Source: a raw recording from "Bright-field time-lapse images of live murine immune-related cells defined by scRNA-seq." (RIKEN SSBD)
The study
The depositors filmed single live mouse cells, then isolated each with an automated cell picker and profiled it by single-cell RNA sequencing, which gave its type. One set covers three cell lines (T cell, leukemia, hematopoietic progenitor), apparently imaged as a mixture (inferred from the file name); another covers primary blood CD4+ T, CD8+ T and B cells.

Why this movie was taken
It is one recording of many in a collection linking label-free images to sequencing-defined cell types, and was not chosen for any event. This cell was assigned to the leukemia line. No treatment or stimulus is recorded; medium, temperature and substrate are unknown. Greyscale bright field, 20x objective, one focal plane; brightness is optical contrast and depends on focus, not a reporter. 30 frames, 1 min apart, 0 to 29 min. The field is a 32 x 32 µm crop, enlarged 4x to 0.08 µm per pixel, with fixed contrast and no frames dropped or averaged. The crop appears re-centred on the cell in each frame (inferred), so travel cannot be measured. No clock or scale bar is shown.

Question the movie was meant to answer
No specific question is recorded; for description, do the cell's outline, size or internal texture change over 29 min, and if so when and how?

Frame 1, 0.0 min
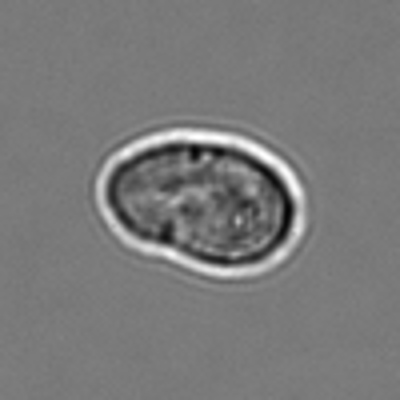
This is a single mouse leukemia cell, a blood-lineage cell that normally grows in suspension. Its shape is set mainly by the actomyosin cortex, a thin contractile layer beneath the plasma membrane, working against internal pressure. Even cortical tension rounds such a cell, whereas local contraction or relaxation can indent it, stretch it or drive a bleb. The nucleus typically fills much of a leukemic blast, leaving limited cytoplasm for mitochondria, vesicles and other organelles. With no stimulus recorded, the movie samples the cell's spontaneous behaviour: whether it holds its shape, migrates, divides or deteriorates.

The cell now departs from a sphere, with a body roughly 15 µm long and 10 µm wide. Its smooth, continuous boundary and lack of blebs give no sign of membrane breakdown. One long side bears a shallow indentation with a dark patch beneath it, and another dark patch lies against the opposite cortex, so the cell may be beginning to constrict at a waist. An early cleavage furrow could produce this, probably late in mitosis, but so could a polarised cell's contractile neck or a lobed resting shape. The granular interior shows neither a clear nuclear border nor separated chromosome masses, so one frame cannot decide; symmetric deepening would favour division.

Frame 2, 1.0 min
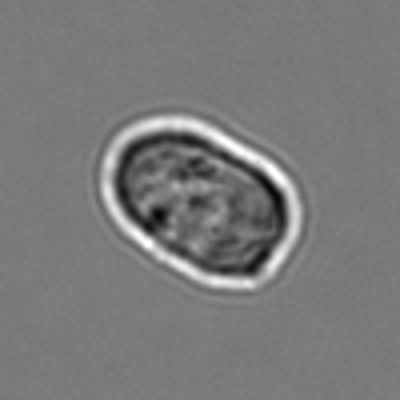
The cell is remodelling its cortex within a minute rather than tightening a waist. The indentation has largely relaxed into a nearly straight flank, the opposite flank has flattened, and one end has pushed out into a blunt corner. A committed cleavage furrow would be expected to hold or deepen, so this weakens the division reading, though one minute does not exclude it.

Shifting actomyosin tension is the likely cause: contraction eases at the old dent while the cortex at the new corner either yields to internal pressure or is pushed by actin assembly. The body's long axis has also tilted. Passive rolling could contribute by presenting a different profile, but the cell stays similar in length and width.

The dark patch near the former dent persists without it, so it is probably an organelle or granule cluster rather than furrow material. The opposite patch no longer abuts the cortex, and dark granules now lie deeper nearby, suggesting cytoplasmic rearrangement or a focus change.

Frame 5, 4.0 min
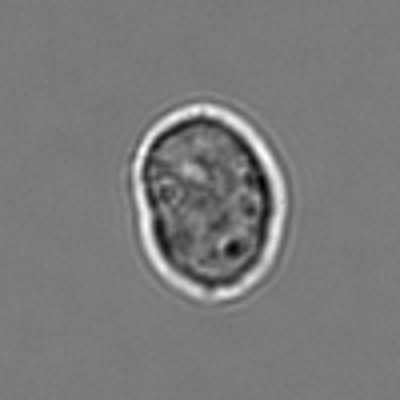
The cell keeps reshaping its cortex for two minutes and then appears to swing round as a whole. The blunt corner rounds off by 2 min, so it did not become a sustained protrusion. The flank near the dark patch dents again at 2 min, then softens into a broad concavity by 3 min. This suggests fluctuating cortical tension, and still no waist is closing, which further weakens the division reading.

Between 3 and 4 min the compact dark body moves about 100 degrees round the cell while staying near one end and on the same side of it, so if it is one body the cell has turned by roughly 100-125 degrees. The outline alone would also fit a turn of about 55 degrees the other way, and other granules do not match well, so some tilt is likely. Probably the cell is loosely attached and was turned by medium flow or its own contractions; remodelling along a new axis is less likely. The body remains discrete away from the cortex, supporting a granule or organelle cluster. A ring-edged vesicle and sharper granules now show, but a changed focal level could have revealed them.

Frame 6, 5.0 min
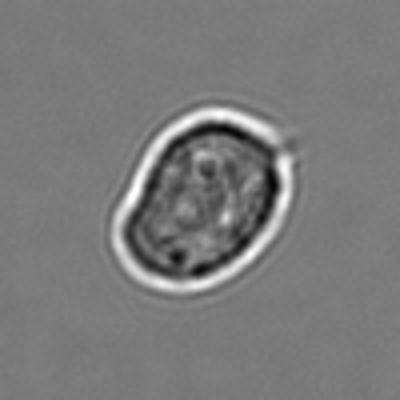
The cell now turns back as a unit, by roughly 50-60 degrees, while its cortex continues to reshape. Its long axis and the compact dark body swing in the same direction, opposite to the dark body's swing a minute earlier, and the body stays near the same end. This supports a loosely held cell pivoting rather than building a new axis, and a reversal fits a steady roll poorly. The ring-edged vesicle turns the same way but further, and now lies deeper from the cortex. That suggests some tilt or cytoplasmic movement on top of the rotation.

One flank bends inward just above the end holding the dark body, while the opposite flank stays convex. This one-sided notch fits local actomyosin contraction better than a closing cleavage furrow, although tilt could also expose it.

At the other end, the bright rim is interrupted beside a small structure just outside the cell. It may be a fine protrusion or tether around which the cell pivots, a shed vesicle or a touching particle; one frame cannot tell.

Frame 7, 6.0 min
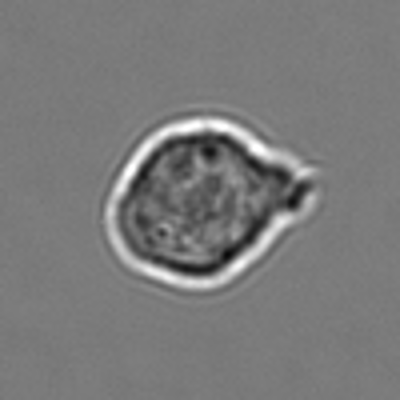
The cell now draws out a tapered projection, roughly 3-4 µm long, while its main body rounds up and the notch in the opposite flank disappears. The projection emerges near the small structure seen at the rim at 5 min, so that structure was probably the start of this protrusion or an adhesion to it, though an attached particle is not excluded. The cytoplasm narrows into a neck, with a dark, rim-edged tip beyond it.

Two mechanisms fit. Actin assembly or pressure may have pushed cytoplasm out through a weakened cortex. Alternatively, the end may be stuck and stretched into a uropod-like tail as the body contracts. The angular neck and rounder body suggest tethering or local contraction more than a smooth, spherical bleb. Such a small, off-centre neck argues further against cytokinesis.

Inside, a dark body now lies near one flank and a small ringed granule lies far from the projection. Rotation, cytoplasmic flow or focus could explain this, so I cannot securely match them to the earlier structures.

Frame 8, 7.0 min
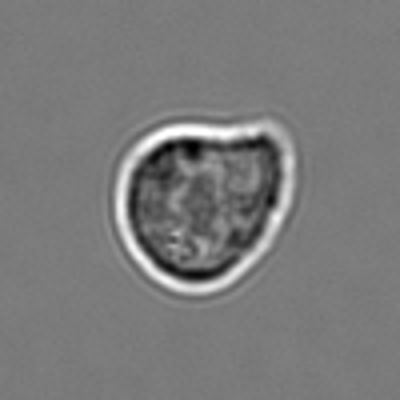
The cell takes back its narrow projection within a minute and replaces it with a broad, blunt lobe. The neck and outlying tip are gone, and the cytoplasm now fills a wide corner bordered by a shallow concavity. A small dark spot and a break in the rim on the lobe's side may be the remnant of the tip, or simply a cortical fold.

The dark body near one flank and the granules near the opposite end have shifted only slightly in the same turning sense, less than the corner has. Modest rotation therefore cannot explain the whole change, so the cortex itself has probably been remodelled. The neck's constriction may have relaxed, or an adhesion may have let go, allowing internal pressure to widen that end. The lobe contains a pale, granule-poor patch, consistent with cytosol entering ahead of organelles, though focus could mimic this.

The quick reversal argues against a stable uropod, and the intact boundary against shedding of a large fragment.

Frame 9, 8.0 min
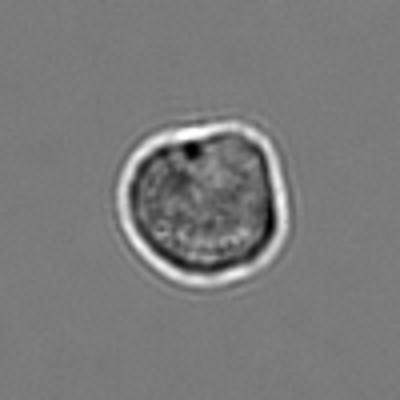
The cell pulls its broad lobe back in and becomes more nearly round, its longest dimension shortening by about 2 µm. The sharp corner becomes a low shoulder, the adjoining concavity shrinks to a slight dent, and the rim break seen at 7 min is gone, so that feature was probably a transient fold or the last of the projection. Cortical tension has probably evened out after an adhesion or local constriction released. The smaller outline need not mean lost volume, because the cell could have thickened out of the plane.

The dark body stays beneath the remaining dent, now more compact and distinct, which argues against much rotation this minute. Far from it, fine granules form a crescent just inside the cortex, bordering a smoother interior. They may be organelles in the cytoplasm around a large nucleus, but no nuclear border is clear and a focal change could have exposed them. No second waist-like indentation appears, so division remains unsupported.

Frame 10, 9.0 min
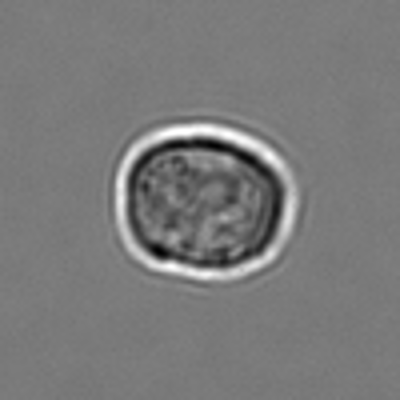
The cell loses its remaining shoulder and settles into a smooth oval, evening out its boundary even as it lengthens again slightly. It is now roughly 13 by 10.5 µm, against about 12.5 by 11 µm a minute earlier, so its outline is smoother but less round. Most of its boundary is evenly convex, as expected if local cortical contractions have eased; mild elongation could be active tension around the sides or simply a tilted view. The darker, more continuous inner edge could reflect a thicker cell, but a focus change would look similar.

The compact dark body is gone from its old place, and the granule crescent has broken up. A dark patch now lies on the opposite side beside a shallow dent, while small granules gather near another part of the cortex. The cell has probably rolled, partly out of the plane, because a simple in-plane turn does not place all these features. The patch may be the same body, but I cannot confirm it.

Faint arcs inside one end could be a nuclear edge or optical fringes. The single dent again gives no support for a cleavage furrow.

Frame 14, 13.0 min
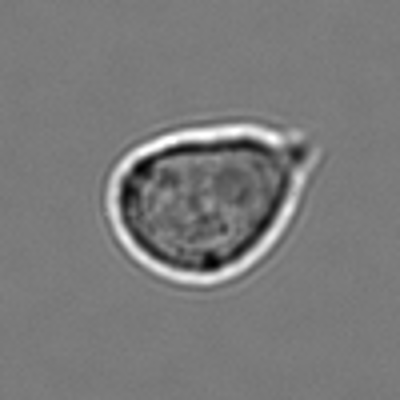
The cell gives up its rounded shape and draws one end out into a tapered tail, ending the recovery seen by 9 min. It stays a flat-sided oval at 10 min, then develops a shallow flank dent and an irregular rim nearby at 11 min. By 12 min one end narrows around a break in the rim, and by 13 min the cell is a teardrop with a small, dark tip about 2 µm beyond the body.

A rim interruption also came before the 6 min projection, so this cell probably forms such projections repeatedly. Cortical contraction around an adhesive or uropod-like end could produce the taper, as could a tether pulling on it. The 7 min reversal therefore argued against a stable uropod, but not a transient one. Whether the same cortical site is reused is unclear.

Between 12 and 13 min the pointed end swings by roughly 40 degrees, while a dark patch opposite shifts the same way by only about 15-20 degrees. If that is the same patch, the cell turned a little and remodelling of the cortex moved the projection the rest of the way. The cell still forms no paired furrow.

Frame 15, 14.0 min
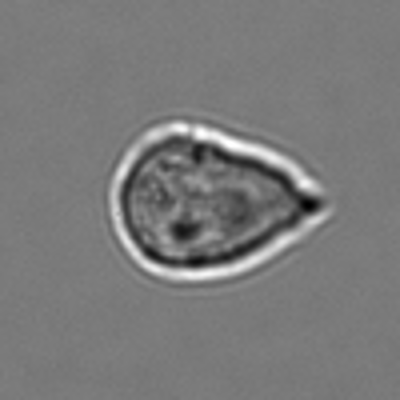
The cell keeps its tapered tail for at least another minute and draws more of its body into it. At 13 min the dark tip sat beyond a break in the rim, but now both flanks run almost straight into it, giving a sharper cone without obvious overall lengthening. Cortical contraction toward a uropod-like end could do this, as could tension against an adhesion; an actin-rich leading edge would more often be broad.

The cell also turns largely as a unit. The tip swings by about 30 degrees, while two dark patches and a diffuse grey area near the tail move the same way by roughly 40-55 degrees. Unlike the 12-13 min swing, this needs little relocation of the projection along the cortex, so it is probably the same tail. One patch now lies deeper from the cortex, suggesting some tilt or cytoplasmic movement.

The other patch adjoins a small new rim break, perhaps a cortical fold. Breaks preceded earlier projections, but nothing protrudes here yet.

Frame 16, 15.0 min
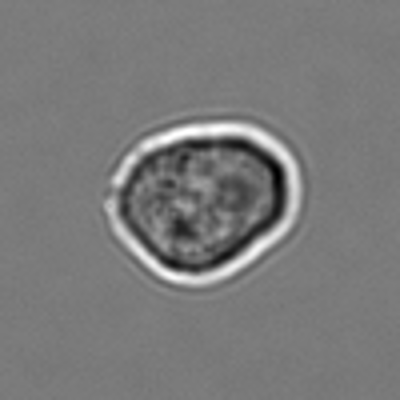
The cell takes back its tail within a minute, and the former point becomes a broad, blunt end. The body shortens by roughly 2-3 µm while its width barely changes, much as the 6 min projection gave way to a lobe. Probably an adhesion or tether let go, or the contraction narrowing that end relaxed, so cortical tension and internal pressure could round it. Recoil toward or away from an attachment cannot be tested because the crop follows the cell.

The two dark patches and the diffuse grey area stay nearly in place, so this is local cortical remodelling rather than a turn that hides the tail. The grey area now looks ring-like, perhaps through a small focal change.

The rim break beside the upper patch has closed without a projection, so a break does not reliably predict one. A new break with a tiny bead appears nearly opposite the lost tail; it may be a fresh protrusion, a tether or a touching particle.

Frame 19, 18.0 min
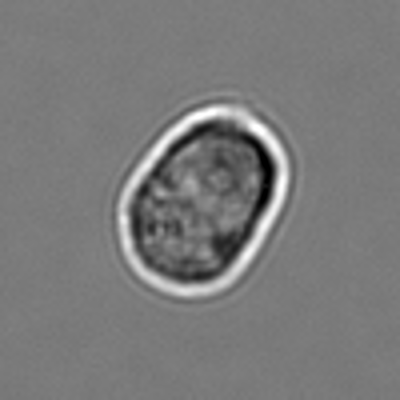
The cell rounds up briefly, then elongates again and turns as a unit, without extending another tail. By 16 min it is nearly round, and the beaded rim break is gone, so that contact or protrusion was short-lived. At 17 min it lengthens, one flank dents and a new rim break opens at one end; by 18 min this has faded to a thin patch of rim with nothing protruding. This is a second break that yields no tail, probably a cortical fold or an aborted protrusion.

From 17 to 18 min the long axis, dark patch, granules and ring-like area all swing the same way by roughly 30-40 degrees, pointing to rotation of a loosely held cell. The ring and granules keep their relative sides throughout, so the ring is probably a real structure, perhaps a nucleolus or vesicle. The smoother half around it may hold an off-centre nucleus, with organelles crowded opposite.

Both long flanks now flatten, but shallowly; actomyosin tension around the sides explains this without requiring a cleavage furrow.

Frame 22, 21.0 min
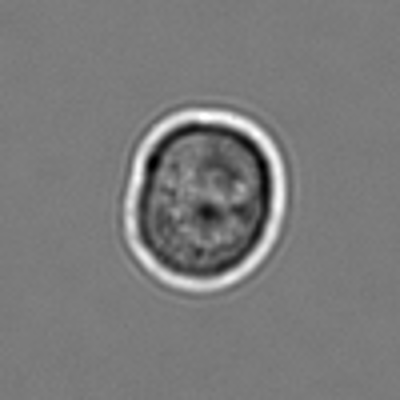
The cell briefly tightens around its middle and then lets go, which fits pulsed cortical contraction better than division. The flat flanks of 18 min bow outward by 19 min, then at 20 min both indent, with a sharp notch on one side and a broad concavity on the other. This is the first clear paired waist, so cytokinesis had to be reconsidered, but by 21 min only a slight notch remains and the cell is a smoother, shorter oval. A committed cleavage furrow would probably have deepened, and no separated chromosome masses appear.

The waist lies roughly between the smoother half, perhaps containing the nucleus, and the granule-rich half. Migrating leukocytes can form such actomyosin constrictions, but travel cannot be tested here.

The compact dark body moves from beside the cortex to near the centre, nearly 3 µm over three minutes. The ring-like area barely shifts, making simple in-plane rotation unlikely. Cytoplasmic flow or transport could carry the body inward, although rolling out of the plane could also bring it over the centre, and granules become less distinct.

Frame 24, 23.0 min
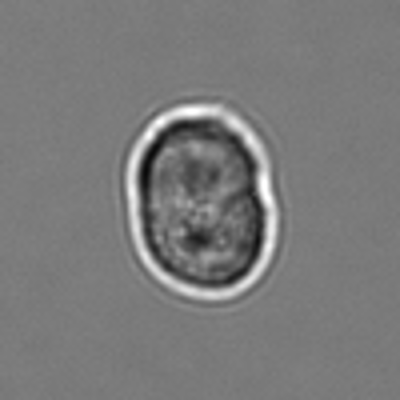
The cell pulls itself back out of its rounder form, lengthening by about 1.5 µm while cortical tension becomes uneven again. At 22 min its flanks flatten and one end forms a sharp corner, with a granular band of cytoplasm beneath it. By 23 min the corner is only a low shoulder, and the shoulder, band, dark body and grey area have all swung the same way by roughly 35-40 degrees, so the cell has largely turned as a unit.

The flank that was straight at 22 min now buckles into a notch, and a fine dark line runs inward from it, probably a membrane fold or the nuclear edge. The notch again lies between the smoother and granule-rich halves, so constriction may favour that boundary. The opposite flank barely indents, unlike a symmetric cleavage furrow.

The dark body moves away from the grey area, from about 4 to 5 µm, probably as the cytoplasm stretches. The grey area now shows two dark spots, which favours nucleoli over a vesicle, though focus could alter this.

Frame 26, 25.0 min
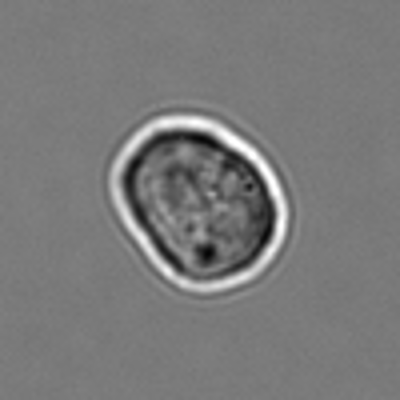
The cell lets its one-sided constriction relax, then swings round as a unit, so this cortical contraction too is temporary. By 24 min the notch is broader, the fine line running in from it has shrunk to a dark patch near the cortex, and the smoother end tapers slightly without forming a tail. The shortening line favours a transient membrane fold over a fixed nuclear edge.

Between 24 and 25 min the long axis, shallow remnant of the notch, grey area and dark body all turn the same way, by roughly 25-50 degrees. A loosely held cell pivoting explains this best. The cell also shortens by about 1 µm, its flank opposite the notch straightens, and no paired furrow forms.

The dark body now sits about 2 µm from the end cortex, against nearly 4 µm at 23 min, partly undoing its earlier inward move. Cytoplasmic flow or tilt could do this. It looks sharper, and small granules appear beneath the former notch, though focus may have revealed them.

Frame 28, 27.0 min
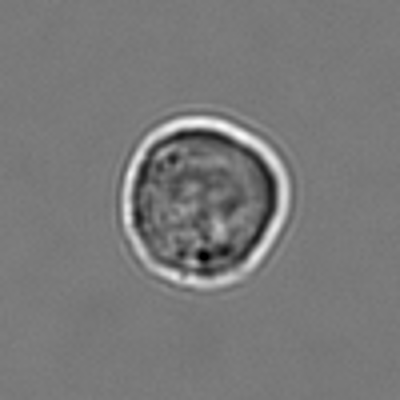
The cell evens out its cortical tension again and rounds up, but its contents do not follow one simple turn. By 26 min the notch remnant has smoothed into a nearly straight flank and the outline is a regular oval. By 27 min the cell is almost as wide as long, about 12 by 11.5 µm, with only low corners and no paired furrow.

From 25 to 26 min the long axis and flank granules swing the same way by roughly 20-30 degrees, while the dark body turns about twice as far and moves inward. At 27 min three dark bodies line up near one end and small granules appear near the cortex roughly opposite. Rolling out of the plane, with some cytoplasmic movement, probably explains this, but the thinner, dimmer rim at 26 min means focus or cell height also changed, so new granules need not be newly placed ones. I cannot tell whether the darkest of the three is the same body.

A small rim break with a tiny bead opens beside this cluster. It may be a fold, fine protrusion or attachment, but no tail has formed.

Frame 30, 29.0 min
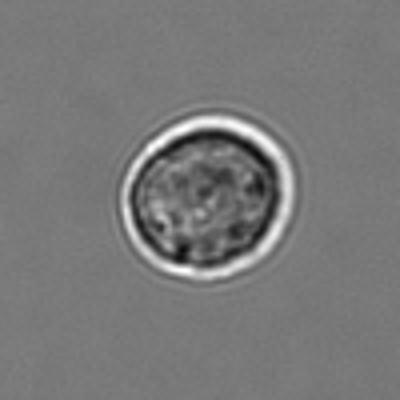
The cell ends as it has behaved throughout, briefly contracting one stretch of cortex and then letting it relax. From 27 to 28 min the three dark bodies and the interrupted rim beside them all shift the same way by about 50 degrees, so a loosely held cell has turned, and the cluster was probably the same three bodies. The flank over them flattens to a slight concavity ending in a blunt corner, probably through local actomyosin tension. No tail follows, and by 29 min the flank bulges again, the rim closes and the cell is a smooth oval with one faint dent elsewhere.

Two of the bodies remain on that side, one now against the cortex, while dark patches appear near the opposite flank; tilt, cytoplasmic movement or focus could explain this.

Over 29 min the cell shows reversible reshaping, including short-lived tails. Its outline area is about 8% smaller in the last four minutes than in the first eight, but that is roughly what rounding up at constant volume would give, so it is no evidence of shrinkage. The cell neither divides nor visibly breaks down, which fits a live, spontaneously contractile blast.

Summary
This leukemia cell is probably shaped by its actomyosin cortex working against internal pressure: even tension rounds it, while local contraction, relaxation or adhesion dents it or draws it out. It begins as an elongated oval with one dent (0 min), which largely relaxes by 1 min. From 3 to 5 min it swings one way and then probably back, as a loosely held cell could. It draws out a narrow, necked projection at 6 min, broadens it into a lobe at 7 min, is nearly round at 8 min and is a smooth oval by 9 min. A second tapered tail shows at 13-14 min and is gone by 15 min. The cell then rounds at 16 min, elongates and turns, and briefly constricts on both flanks at 20 min, relaxing by 21 min. Smaller one-sided contractions and further turns follow, and it ends as a smooth oval at 29 min. No furrow completes and no breakdown is visible. The contractile mechanism is inferred, since neither actin nor myosin is labelled.

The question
The movie answers this partly. Outline change is clear: the cell reshapes repeatedly and reversibly, with projections at 6 and 13-14 min, a paired waist at 20 min and rounder states at 8, 16, 21 and 27-29 min. Its length ranges from about 12 to 16.5 µm. Its outline area falls by about 8% between the first eight and last four minutes, but area is smaller whenever the cell is rounder, and a volume estimated by treating it as a spheroid shows no trend. One focal plane cannot give true volume. Texture also changes, as dark bodies shift and granules appear or fade (9, 21, 27-29 min), but turning, tilt and focus confound this; a thinner rim at 26 min shows that focus or cell height did change. Inward movement of a dark body by about 3 µm during 18-21 min, while the ring-like area barely shifts, is the best hint of internal rearrangement. Why the shape changes remains unanswered.

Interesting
1. The cell makes two tails, each withdrawn or broadened within about one to two minutes of its clearest appearance. They could be transient uropods or stretched adhesions. Unstimulated leukemia cells can polarise: 10-38% of cultured human chronic lymphocytic leukemia cells do so [PMC7010256]. Another cell of this line, filmed in the same set, carries a necked knob in most frames with thin, sheet-like protrusions opposite; this cell keeps neither. Its second tail also grows from the end with the grey, possibly nuclear area, with granules opposite, whereas in migrating T cells the microtubule-organising centre lies behind the nucleus, toward the uropod [PMC2808253], and lysosomes gather in the uropod of motile leukocytes [PMC8184920]. That weakens the uropod reading if the area is the nucleus and the granules include lysosomes. I am confident of the reversibility, but not of the mechanism. Imaging DNA, F-actin, myosin and adhesion markers on adhesive and non-adhesive substrates, with and without myosin inhibition, would separate them.

2. The constrictions at 20 and 23 min lie roughly between a smoother half, perhaps holding the nucleus, and a granule-rich half. Contraction may favour that boundary. Confidence is low to moderate, with only two events and no nuclear label. Labelling DNA and myosin over many cells would test it.

3. The cell repeatedly turns by about 30-60 degrees in a minute, and probably by over 100 degrees from 3 to 4 min. The sense reverses, one way at 17-18, 22-23 and 24-25 min and the other at 4-5, 13-14 and 27-28 min, so steady flow or a steady roll fits poorly. It may pivot on an adhesion, be turned by its own irregular contractions or be disturbed by fluctuating flow. Most of the smaller in-plane turns are fairly secure; their cause is not. Uncropped movies with inert beads, plus imaging of the contact surface, would distinguish these.

